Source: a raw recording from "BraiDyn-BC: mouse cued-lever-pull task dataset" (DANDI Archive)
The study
25 water-restricted, head-fixed mice learned over 15 sessions to pull a lever with the right forelimb within 1 s of a tone and hold it for water, during wide-field cortical imaging. The collection links cortex-wide activity to movement and learning.

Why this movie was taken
It samples training day 10 in female VG1-GC#87 (VGluT1-Cre::Ai162, 106 days), awake. GCaMP6s in excitatory neurons reports population calcium, not single cells, through the intact skull. Olfactory bulbs at top, visual cortex at bottom, left hemisphere on left. Left panel: blue-excited fluorescence, fixed contrast. Right panel: blue minus violet dF/F against each pixel's 25th percentile in this clip, -10.5% (black) to +34.2% (white); some vessel signal may remain. Each frame averages 9 raw frames (about 0.3 s), blurring fast events; 199 frames, 0 to 59.4 s, cut from a longer session. Spatial scale not recorded. Tones (0.2 s): missed at 3.9, 8.2, 12.7, 17.1 s; too short a pull at 22.0, 54.9 s; successful at 27.0, 37.2, 47.4 s. Water: 27.6, 37.7, 48.0 s. Pulls and licks also occur outside trials; load-sensor body movement is highest at 28-30 s.

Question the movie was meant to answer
Does activity across the dorsal cortex change around tones, pulls, licking, water or body movement, and if so where and when?

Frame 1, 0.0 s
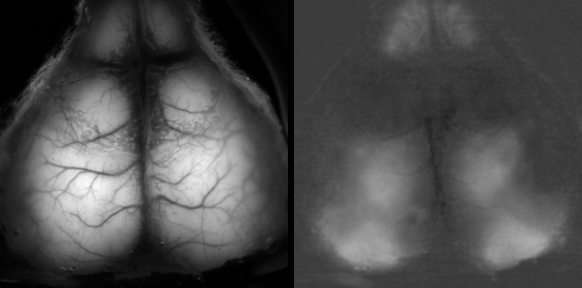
The dorsal cortex of this mouse is a sheet of linked areas: frontal motor fields, the somatosensory body map behind and lateral to them, parietal and midline retrosplenial cortex, and visual cortex at the back, with the olfactory bulbs in front. VGluT1-expressing excitatory neurons carry GCaMP6s, so when they spike, calcium enters, binds the sensor and brightens it; each point pools many cell bodies and much neuropil. From other work, callosal connections and shared thalamic and neuromodulatory input often keep the hemispheres in step, while movement and arousal recruit wide areas. The experiment asks how a tone, a right-forelimb pull (mainly controlled by left motor cortex), licking and water alter this pattern.

Before the first tone, the cortex is already active. Excitatory populations in posterior visual cortex and in a patch probably spanning medial somatosensory (hindlimb/trunk) and parietal cortex sit well above their 25th-percentile level in both hemispheres, as do the olfactory bulbs, while frontal motor cortex stays near its low level. The lever registers a brief uncued pull at 0.2 s, within this first average, so feedback from that movement and its posture may contribute. The near-symmetry fits that, or a shared internal state, better than a one-sided forelimb command, though one frame cannot separate these. The dark midline follows the sagittal sinus, so it probably reflects residual blood signal.

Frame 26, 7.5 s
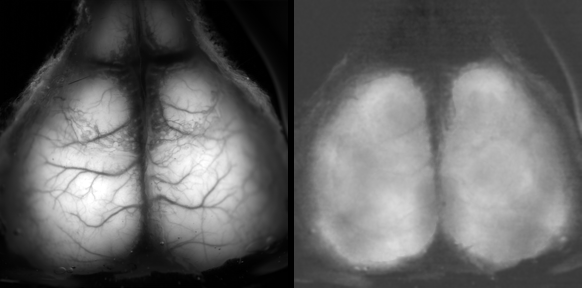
Excitatory populations across the dorsal cortex are rising and falling together in seconds-long, largely bilateral waves, and these start before any tone. The opening posterior pattern was brief: by 1.2 s nearly the whole cortex had gone quiet. Calcium then climbed broadly, and by 3.6 s, still before the first tone, it was highest in parietal, retrosplenial and medial posterior cortex.

From about 4.2 s, just after the missed tone, posterior and medial areas fell while a frontal-to-lateral somatosensory band, probably including forelimb and orofacial fields, strengthened on both sides. By 5.7 s this had become a split, with frontal and anterolateral cortex about 11-18% above baseline and retrosplenial cortex about 5% below. A delayed response to the tone or a small face movement could produce this, but so could the ongoing wave; the lick sensor and lever registered nothing and body movement was below average, so licking or a pull is unlikely. By 7.5 s both hemispheres were high almost everywhere, again before a tone (8.2 s).

The olfactory bulbs stayed low meanwhile, so this is not a uniform brightness change. Shared thalamocortical or neuromodulatory drive, perhaps reflecting drifting arousal or disengagement, would fit.

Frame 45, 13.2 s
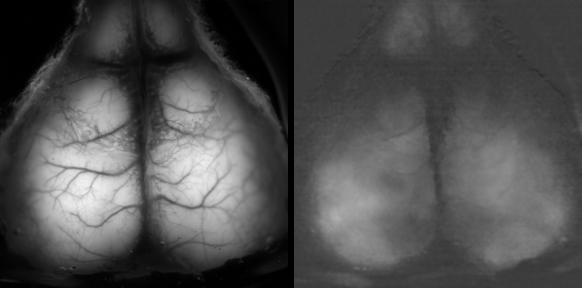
The excitatory network breaks out of its cortex-wide high state into a specific bilateral circuit, probably the whisker sensorimotor system. Activity is already widespread at 8.4 s, just after the second missed tone, so a tone response cannot be separated from it. By 9.3 s frontal and anterolateral cortex are falling while posterior areas stay high.

By 10.2 s lateral somatosensory cortex, probably the barrel field, stands out on both sides with a smaller medial frontal focus, probably whisker or secondary motor cortex. This pairing strengthens to a peak at 11.4 s, when the barrel fields are about 28-33% and the frontal foci about 24% above baseline. In other work these areas are connected and active during whisking; a spontaneous cortical motif could look similar. No lick or lever contact is registered, so licking or a forelimb pull does not explain it.

The pattern eases by 12.3 s, then holds roughly level until the missed tone at 12.7 s. Most of the collapse follows within the next 0.8 s. That timing permits a tone-triggered change of state, but a spontaneous end to the bout is equally possible. The olfactory bulbs begin to rise as frontal cortex falls, perhaps with a change in sniffing.

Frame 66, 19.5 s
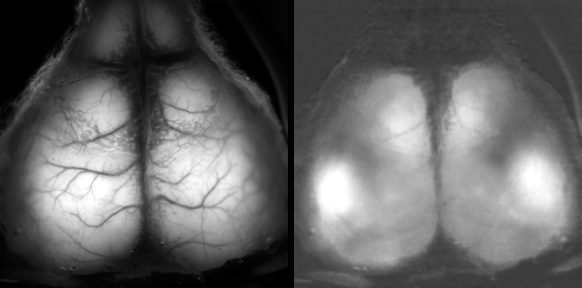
After a brief front-to-back split, the probable whisker sensorimotor circuit re-engages. At 13.8-14.1 s, just over a second after the missed 12.7 s tone, frontal and anterolateral populations rise about 10-17% above baseline on both sides while parietal, retrosplenial and visual cortex fall below it. Activity then spreads moderately through medial frontal and lateral somatosensory cortex by 15.3 s. Bilateral visual cortex takes over, peaking at 16.8 s and already easing when the fourth missed tone arrives (17.1 s), so that tone did not cause it.

From 18.0 s, about 0.9 s after the tone, the probable barrel fields and medial frontal foci, probably whisker/secondary motor cortex, rise together as visual cortex falls. By 19.5 s the barrel fields reach the display ceiling on both sides, about as strongly as at 11.4 s, with a broad moderate rise behind them. A whisking bout would fit. In other work, thalamic and secondary somatosensory input, rather than motor cortex, drives most whisking-related barrel activity (PMC10860602), so the frontal focus may accompany the barrel activity without causing it.

The gradual build over 1.5 s is slow for a simple auditory response, and no lick or pull is registered. A tone-triggered state change remains possible, but a recurring spontaneous motif fits as well. The olfactory bulbs are low again, opposite to frontal cortex.

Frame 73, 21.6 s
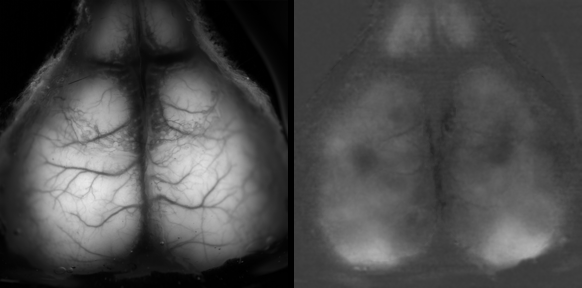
The probable whisker circuit fires a second burst and then shuts down, handing the cortex back to a visual-dominated state. The barrel fields fall from their peak within about 0.3-0.6 s, while a band curving behind and medial to them, probably posterior parietal or rostral higher visual cortex, stays active longest, most clearly on the left. At 20.4-20.7 s the barrel fields and medial frontal foci rise again together on both sides. GCaMP6s only decays without new spiking, so this is a fresh volley, perhaps a second whisking bout or recurrent excitation within the circuit.

From 21.0 s both foci fade. Bilateral visual cortex is strongest at 21.0-21.3 s and stands out over a quieter cortex by 21.6 s. It peaks again without a tone just before it, which argues against a tone-driven explanation. A bilateral patch between the barrel fields and midline, probably forelimb somatosensory cortex, is moderately active at first but drops below its neighbours from 20.4 s; no pull is registered. The olfactory bulbs rise as frontal cortex falls, repeating their opposition, while motor cortex is becoming quiet.

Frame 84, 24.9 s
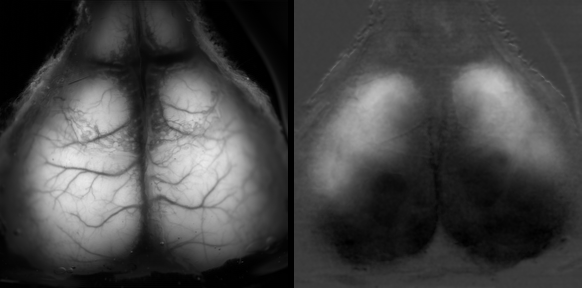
The cortex first quiets through the 22.0 s tone and its too-short pull, then abruptly switches on a bilateral frontal and lateral sensorimotor network. Visual populations are still high at 22.2-22.5 s but fade by 23.4 s, while medial frontal and midline areas sink. Brief lever contacts come at 22.8 and 23.6 s, yet no left motor focus marks either, so a weak, brief command may be lost in averaging and slow calcium signals.

At 24.3 s anterior frontal cortex begins to rise on both sides; by 24.9 s activity spans motor cortex and anterolateral, probably orofacial and forelimb, somatosensory cortex, while parietal, retrosplenial and visual areas fall below baseline. Slightly shifted scalp edges hint at head or face movement, but no lick or pull is registered from 24 s and the load sensor is at its quietest (0.4 of average), so licking or a large body movement is unlikely. A spontaneous state or delayed task-related preparation would fit better than a simple tone response. The posterior drop appears in the uncorrected fluorescence too, so blood correction alone does not create it; reduced firing is likely to contribute. The olfactory bulbs, high in the quiet phase, fall as frontal cortex rises, extending their opposition.

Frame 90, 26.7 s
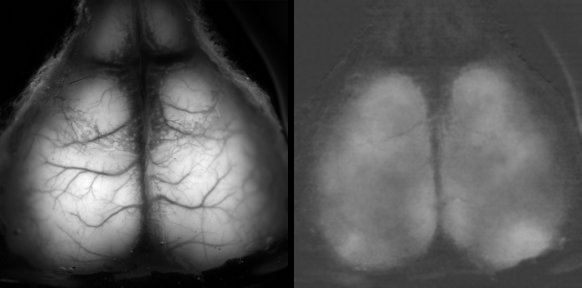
The cortex leaves its split state, with front active and back silent, and re-engages nearly everywhere just before the 27.0 s tone. Frontal and anterolateral sensorimotor populations strengthen until about 25.8 s, while visual cortex sinks further, to the display floor. The slightly shifted scalp edges then settle as this frontal activity eases, which fits a small head or face movement; with no lick or pull registered, an internal state such as preparation is the main alternative.

Recovery travels backward: parietal and medial cortex lift at 25.8 s, retrosplenial cortex stands out along the midline by 26.1 s, and visual cortex follows from 26.4 s, ending brightest in a right lateral visual area. The climb from floor to high within about 0.6 s, seen in the uncorrected fluorescence as well, points to renewed spiking and makes slow blood signal alone a poor explanation. Release from suppression, or a rise in arousal through shared thalamic or neuromodulatory input, would fit.

The olfactory bulbs stay low. The coming trial therefore meets a broadly active cortex, unlike the quieting one before the 22.0 s tone, but the missed 8.2 s tone also met a high state, so this alone does not predict success.

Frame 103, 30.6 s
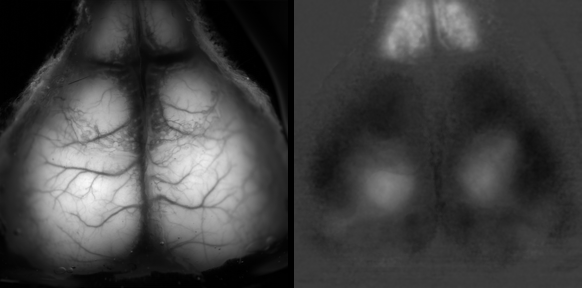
Around the rewarded pull, the cortex narrows from broad activation to a body-movement pattern. At 27.3 s, after the tone but just before the pull (27.5-27.8 s), excitatory populations are high in both hemispheres, with lateral somatosensory cortex stronger on the right. As the pull ends, activity sharpens over medial somatosensory cortex, probably hindlimb/trunk, and adjoining parietal cortex. A patch in front of and lateral to these, probably forelimb cortex, becomes one-sided: by 28.5 s the left reaches about 31% while the right dips to 16%. That left bias about 1 s after a right-forelimb pull fits forelimb feedback, although frontal motor cortex shows no left dominance. The medial patches stay at or near the display ceiling through 28.5-29.7 s, strongest on the left, alongside visual cortex, then weaken but remain raised at 30.6 s.

That matches the peak in load-sensor movement at 28-30 s, so limb and trunk feedback, perhaps from a postural adjustment, is the best explanation. The lick sensor registers no contact with the water delivered at 27.6 s, so drinking is not evident here; anterolateral orofacial cortex meanwhile falls. By 30.6 s frontal and lateral areas are below baseline, through suppression or residual blood signal.

The olfactory bulbs rise from about 27.3 s and stay high, probably with sniffing. Their rise begins while much of the cortex is active, so any opposition is specifically to frontal cortex.

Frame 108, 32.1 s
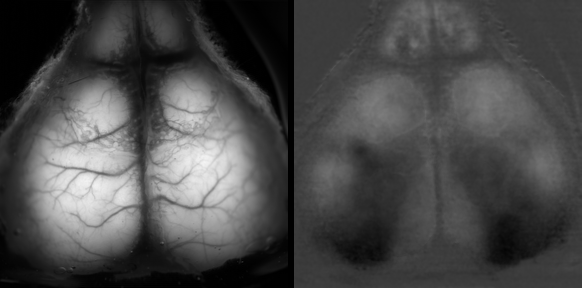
The cortex completes its post-movement shutdown, then flips into a frontal and lateral sensorimotor state with no tone. The probable limb/trunk and parietal patches decay until about 31.5 s, outlasting the 28-30 s movement peak; lingering GCaMP6s calcium or continued firing could explain that tail. Frontal and anterolateral cortex meanwhile sink to their lowest level so far.

Between 31.5 and 32.1 s both frontal motor areas swing from this trough to above baseline, joined by lateral somatosensory foci, probably barrel field, and by retrosplenial cortex, while parietal stays low and visual cortex drops close to the display floor. The midline sinus is still unremarkable, so renewed spiking, perhaps on release from suppression, is the likelier cause. No tone, lever or lick contact has been registered since the pull ended, so frontal cortex may be preparing a movement. In other work, pyramidal neurons of the mouth motor field carry information about a licking bout about 0.3 s before the first contact (PMC10255067). Sharper scalp edges suggest head or face movement, so whisking remains possible.

The olfactory bulbs begin falling by 31.2-31.5 s, before frontal cortex recovers, so their opposition is not a strict mirror of it.

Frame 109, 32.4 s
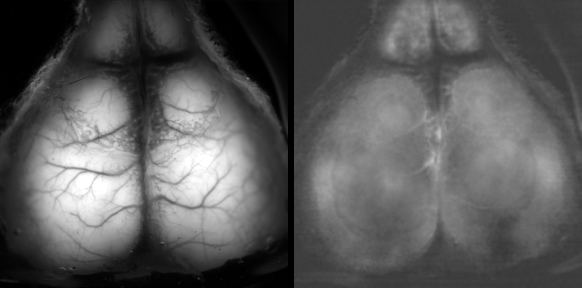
The cortex leaves its front-and-lateral state within about 0.3 s as the mouse starts licking; the lick sensor registers contacts from 32.4 s, the first since water was delivered at 27.6 s, so it may be collecting that drop. Frontal and lateral sensorimotor populations were already active in the frame before, as expected of lick preparation, though a spontaneous switch cannot be excluded. Parietal, limb/trunk and visual populations now climb in both hemispheres, with visual cortex leaving the display floor, though a right posterior patch lags. Lateral somatosensory cortex, probably barrel field, brightens further and frontal motor cortex stays raised, so the posterior rise adds to the sensorimotor pattern rather than replacing it. Orofacial feedback, arousal or release from posterior suppression would fit.

The midline sinus and a left vein joining it also brighten sharply, far more before blood correction than after it, and these contain no neurons. Brain movement or displaced venous blood at lick onset therefore probably adds to the jump. The regional foci still favour some neural contribution.

The olfactory bulbs rise again while frontal cortex is active, further weakening their opposition.

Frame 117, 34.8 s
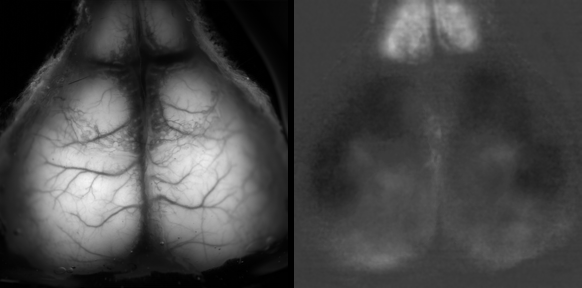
As the mouse licks (to 33.6 s) and pulls the lever without a tone (32.8-33.8 s), the cortex repeats much of the earlier sequence: broad activation narrows to limb/trunk and parietal cortex, then shuts down. From 32.7 s frontal and probable barrel-field populations fall, while medial somatosensory and parietal patches strengthen on both sides and stay high through 33.6 s. By then the right barrel field is a low island ringed by active cortex, so the whisker-type state has given way, probably to limb and postural feedback from the pull. The limb patches are about equal in the two hemispheres, without the left bias seen at 28.5 s. No new water is delivered, but the earlier drop may be being drunk, so the recurrence shows that a cue is unnecessary without excluding reward.

The sinus signal falls by about half by 33.3 s while these patches persist, supporting genuine neural activity beneath the transient vascular or motion contribution.

Most activity drains by 34.5 s, soon after the movements stop, with posterior visual cortex lasting longest. At 34.8 s frontal, anterolateral and barrel cortex are below baseline, through reduced firing or residual blood signal. The olfactory bulbs stay high throughout, outlasting the frontal fall, perhaps with continued sniffing.

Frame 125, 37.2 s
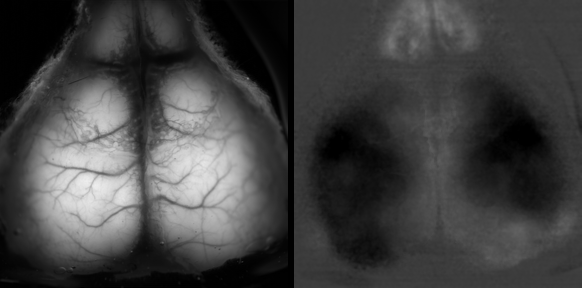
The cortex sinks into its deepest cortex-wide trough so far just before the 37.2 s tone, after one brief rebound. With no lick or pull registered, parietal, limb/trunk and visual populations rise modestly in both hemispheres at 35.7 s; by 36.0 s a small right somatosensory focus stands out, then fades. By 36.9 s anterolateral and lateral somatosensory cortex reach the display floor on both sides, with frontal cortex just above it. Left visual cortex falls too, while right visual cortex stays slightly raised. Reduced excitatory drive during a quiet pause would fit, but the uncorrected fluorescence falls only a few per cent here, so a good part of the depth comes from the blood correction. A global vascular change would not readily explain the visual asymmetry.

At 37.2 s frontal and medial populations begin to recover, somewhat more on the left, while lateral somatosensory cortex stays low. This precedes the recorded pull (37.6 s), so it could be the start of tone or preparatory activity, but spontaneous recovery is equally possible. This successful trial thus starts from a trough, unlike the first, so neither state is required for success. The olfactory bulbs decline as frontal cortex sinks, again contradicting a strict opposition.

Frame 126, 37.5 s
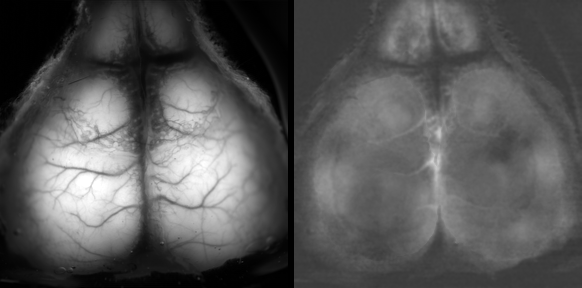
The cortex snaps out of its trough as the mouse pulls the lever and begins to lick, both registered from 37.6 s, just after the tone and before water at 37.7 s. Frontal motor populations, already recovering, and a far-lateral strip rise to above baseline on both sides. The strip is probably lateral barrel or secondary somatosensory cortex, though auditory cortex lies nearby, so a tone response, pull and lick commands, and limb, face or whisker feedback all overlap within this 0.3 s.

The two frontal foci are similar, without clear left dominance. Anterolateral somatosensory cortex, however, recovers more fully on the left, while a low patch persists on the right; this weakly fits right-forelimb use. Left visual cortex still lags.

The sinus and its joining veins also brighten sharply, as at the lick onset at 32.4 s. They do so far more before blood correction than after it, so brain movement or displaced venous blood, rather than calcium, probably produces the flash and inflates the general lift; the regional foci are more trustworthy. The olfactory bulbs rise slightly alongside frontal cortex.

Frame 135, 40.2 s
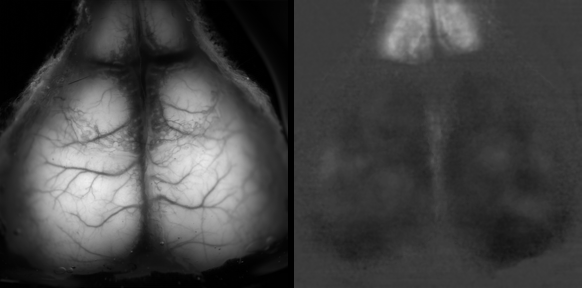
During the second reward, bilateral orofacial and limb somatosensory cortex is active while the mouse licks (37.6-38.7 s) and holds the lever (37.6-39.7 s), then the cortex shuts down. At 37.8 s, just after water, excitatory activity is broadly raised, with a focus emerging first on the left, probably in forelimb cortex. By 38.4 s this focus has a weaker match on the right, about 15% against 21%, and far-lateral foci, probably barrel or secondary somatosensory cortex, stand out on both sides. The left-first, left-stronger pattern fits right-forelimb feedback; its bilateral spread also fits posture, licking or whisking.

The sinus and veins fade by 38.4 s while these foci strengthen, so the foci are probably neural and the midline flash mostly motion or vascular.

Anterolateral cortex stays raised during the main lick bout and, with frontal cortex, empties by about 39.0-39.3 s as it ends. This is compatible with an orofacial licking signal, although the pull overlaps it. The foci fade more slowly, and a right posterolateral patch, probably a lateral visual area, persists to 39.6 s. By 40.2 s most cortex is below baseline, visual cortex lowest, through reduced firing or residual blood signal. The olfactory bulbs brighten by 38.4 s and stay high, perhaps with sniffing.

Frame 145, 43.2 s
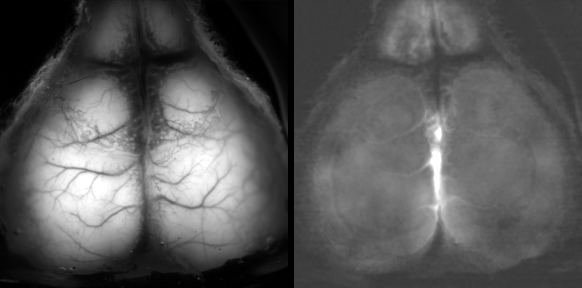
The cortex cycles through two shared troughs, with a weak activity wave between them, then is recruited by an uncued pull and licking. By 40.8 s anterolateral and lateral somatosensory populations are near the display floor on both sides. Medial frontal and retrosplenial cortex recover first, at 41.1 s, while lateral somatosensory cortex stays low. That medial-first order resembles 37.2 s and here no pull or lick follows promptly, so such recovery need not be task-driven.

By 41.4-41.7 s lateral somatosensory and parietal foci appear in both hemispheres, probably barrel and limb/trunk cortex, then fade within 0.6 s. By 42.6 s the second trough is deepest in visual cortex. Alternating synchronous drive and silence, perhaps in a low-arousal pause, would fit.

The mouse then pulls from 43.0 s and licks from 43.1 s. By 43.2 s the cortex lifts broadly but with little regional structure, while the sinus and veins flare. Movement or blood signal may therefore explain much of the lift, and the flare belongs to pulling and licking rather than to cue or reward. The olfactory bulbs dim into the second trough, falling alongside frontal cortex.

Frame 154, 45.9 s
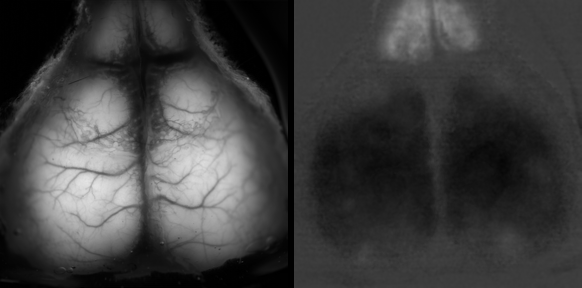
The uncued pull (to 43.9 s) and licking (to 43.6 s) bring a bilateral somatosensory burst and then a deep shutdown, without tone or water. By 43.8 s the sinus signal has fallen to about a third, while foci stand out in medial somatosensory, probably limb/trunk and forelimb, and parietal cortex on both sides, so a real excitatory volley probably accompanied the flare. This resembles the sequences after 32.4 and 37.5 s, which also began with licking and a pull. Movement that shifts the brain and then sends limb and face feedback fits all three, with reward unnecessary. The forelimb foci are about equal in the two hemispheres, so posture or licking may contribute as much as the right-forelimb pull.

At 44.4 s, after the movements end, visual cortex joins as frontal cortex stays quiet; by 45.0 s most activity has drained. Visual cortex rises again on both sides at 45.6 s over already silent frontal and somatosensory areas, then falls within about 0.3 s, leaving nearly the whole cortex low. GCaMP6s usually decays more slowly, so residual blood signal probably deepens this trough alongside reduced firing.

The olfactory bulbs brighten by 43.8 s and stay high, so the darkening is cortex-specific; sniffing may continue.

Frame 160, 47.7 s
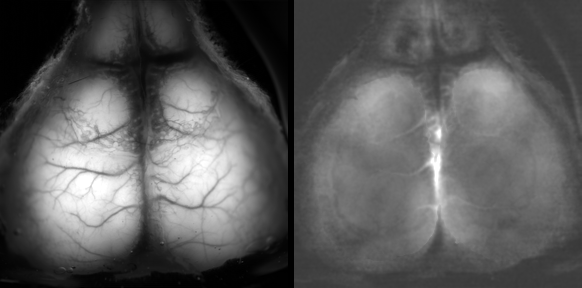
The cortex leaves its trough before the 47.4 s tone, so the start of this frontal activation cannot be a response to the cue. Somatosensory populations sink to the display floor by 46.5 s. At 46.8 s anterolateral frontal and retrosplenial cortex recover on both sides. By 47.1 s frontal cortex is well raised, with far-lateral foci, probably barrel or secondary somatosensory cortex, while posterior visual cortex stays silent. This closely repeats the switch at 31.5-32.1 s, which also preceded licking. Here the first lick comes at 47.6 s, about 0.5-0.8 s after the rise begins, so lick or pull preparation is a good explanation; scalp edges also suggest head or face movement.

At 47.4 s frontal activity strengthens while the lateral foci ease, with no left forelimb dominance. By 47.7 s, between tone and water, parietal and visual cortex lift broadly as the sinus and veins flare, so motion or blood signal probably inflates that rise. The lever record resumes only at 48.0 s, so this flare, like that at 32.4 s, begins with licking before the recorded pull and appears tied more closely to the tongue and face than to the forelimb.

The olfactory bulbs are low as frontal cortex rises.

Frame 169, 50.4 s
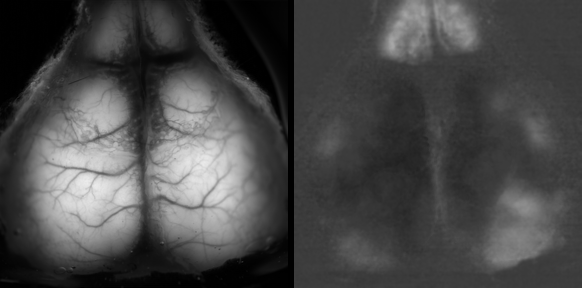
The cortex shuts down after the third reward even though the mouse keeps licking (to 49.1 s) and pulling (to 49.7 s), so the broad activation marks the onset of movement more than its maintenance. At water delivery (48.0 s), activity is broadly raised in both hemispheres. By 48.6 s much of it has drained, leaving a weak, diffuse somatosensory remnant. The limb burst is weaker than after the second reward and shows little left bias. Anterolateral cortex rises with lick onset but falls before licking stops, so any orofacial signal is transient.

Visual cortex then stays raised on both sides through 49.8 s, with far-lateral strips, probably barrel or secondary somatosensory cortex. By 50.4 s, with licking and pulling over, frontal and medial areas are below baseline, yet right visual cortex and a focus just in front of it strengthen while left visual cortex weakens. Such one-sided growth suggests local excitation, perhaps from asymmetric visual input, rather than a global blood change.

The olfactory bulbs brighten by 48.6 s and stay high, as after both earlier rewards, but also after the unrewarded 43.2 s bout, so sniffing linked to movement or state could explain it.

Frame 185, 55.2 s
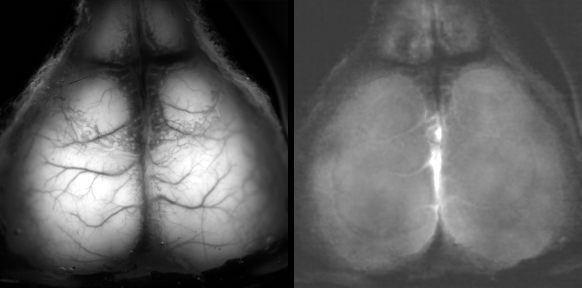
The mouse licks (51.0-51.6 s) and briefly pulls (51.1 s) without a tone, and the cortex runs another cycle of flare, burst and shutdown before recovering ahead of the 54.9 s tone. At 51.0-51.3 s the sinus flares as excitatory activity lifts in both hemispheres. By 51.6 s a probable forelimb and neighbouring limb/trunk patch is strongly one-sided, its forelimb part about 16% on the left against 6% on the right, as expected of feedback from a right-forelimb pull. It and bilateral visual cortex persist at 51.9 s after the sinus has faded, so these are probably neural.

By 53.7 s lateral somatosensory and visual cortex are at the display floor, while midline areas are spared. At 54.0-54.3 s medial frontal and retrosplenial cortex recover with bilateral foci, probably barrel field, over still-silent visual cortex. This repeats the switches at 31.5 and 46.8 s, again before a movement bout, so lick or pull preparation is likely.

The too-short pull and licking both begin at 55.0 s. By 55.2 s the cortex lifts almost uniformly, without left motor dominance, as the sinus flares. Flares thus accompany licking and pulling whether or not reward follows. The olfactory bulbs fall by 53.7 s, before frontal recovery.

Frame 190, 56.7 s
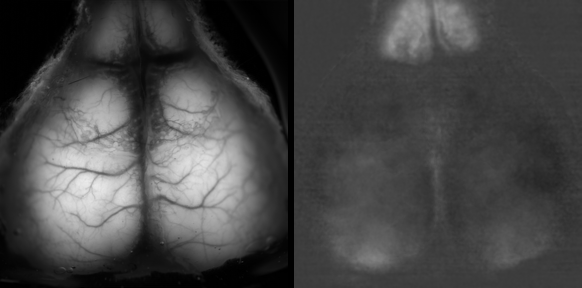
The too-short pull comes with the same flare, somatosensory burst and shutdown seen around rewarded pulls, although no water comes; the mouse licks anyway (55.0-55.8 s) and pulls again at 55.4-55.8 s. As the sinus signal fades from 55.5 s, excitatory populations remain raised in lateral-to-medial somatosensory cortex, probably limb and barrel fields. This activity is stronger and more compact on the left through 56.1 s, about 16% against 9% in probable forelimb cortex, while the right side is patchier. Feedback from the right forelimb fits this bias, with licking, whisker or postural input reaching both sides; left frontal motor cortex still shows no matching dominance.

Frontal and anterolateral populations fall as licking ends, somatosensory areas largely drain by 56.7 s, and posterior visual cortex lasts longest on both sides. At 56.7 s only a weak visual remnant survives, stronger on the left, while right lateral somatosensory cortex is below baseline, through reduced firing or residual blood signal.

The olfactory bulbs brighten from 55.5 s and stay high throughout the cortical decline. Neither this rise nor the shutdown therefore needs reward; movement-linked sniffing and a post-movement change of state remain plausible.

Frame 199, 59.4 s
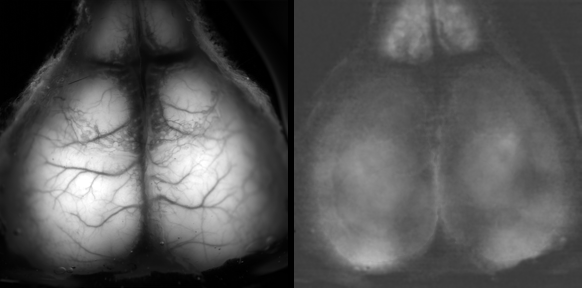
The cortex ends the movie with another uncued pull (58.7-58.9 s) and lick bout (58.8-59.1 s), about four seconds after the too-short pull. Excitatory populations sink by 57.0 s, most deeply in frontal and anterolateral cortex, lift weakly and diffusely at 57.6 s without any lick or pull, then fall toward the floor in somatosensory cortex by 58.5 s, with medial frontal cortex relatively spared. At 58.8 s frontal foci and far-lateral strips rise as the sinus and veins flare with the movement. By 59.4 s the flare has faded, while limb/trunk-parietal patches and visual cortex strengthen on both sides, which supports neural activity beneath it. Sensory feedback from pulling, licking and posture would fit.

The olfactory bulbs dim by 58.5 s, then brighten as somatosensory cortex activates, perhaps through movement-linked sniffing.

Across the movie, activity changes clearly around lick and pull bouts, cued or not, and frontal cortex sometimes rises before them. Licking and pulling almost always overlap, so their parts cannot be fully separated; a left forelimb bias follows some pulls. No consistent tone response or left-motor dominance was isolated, and weaker waves without either movement show that internal state contributes too.

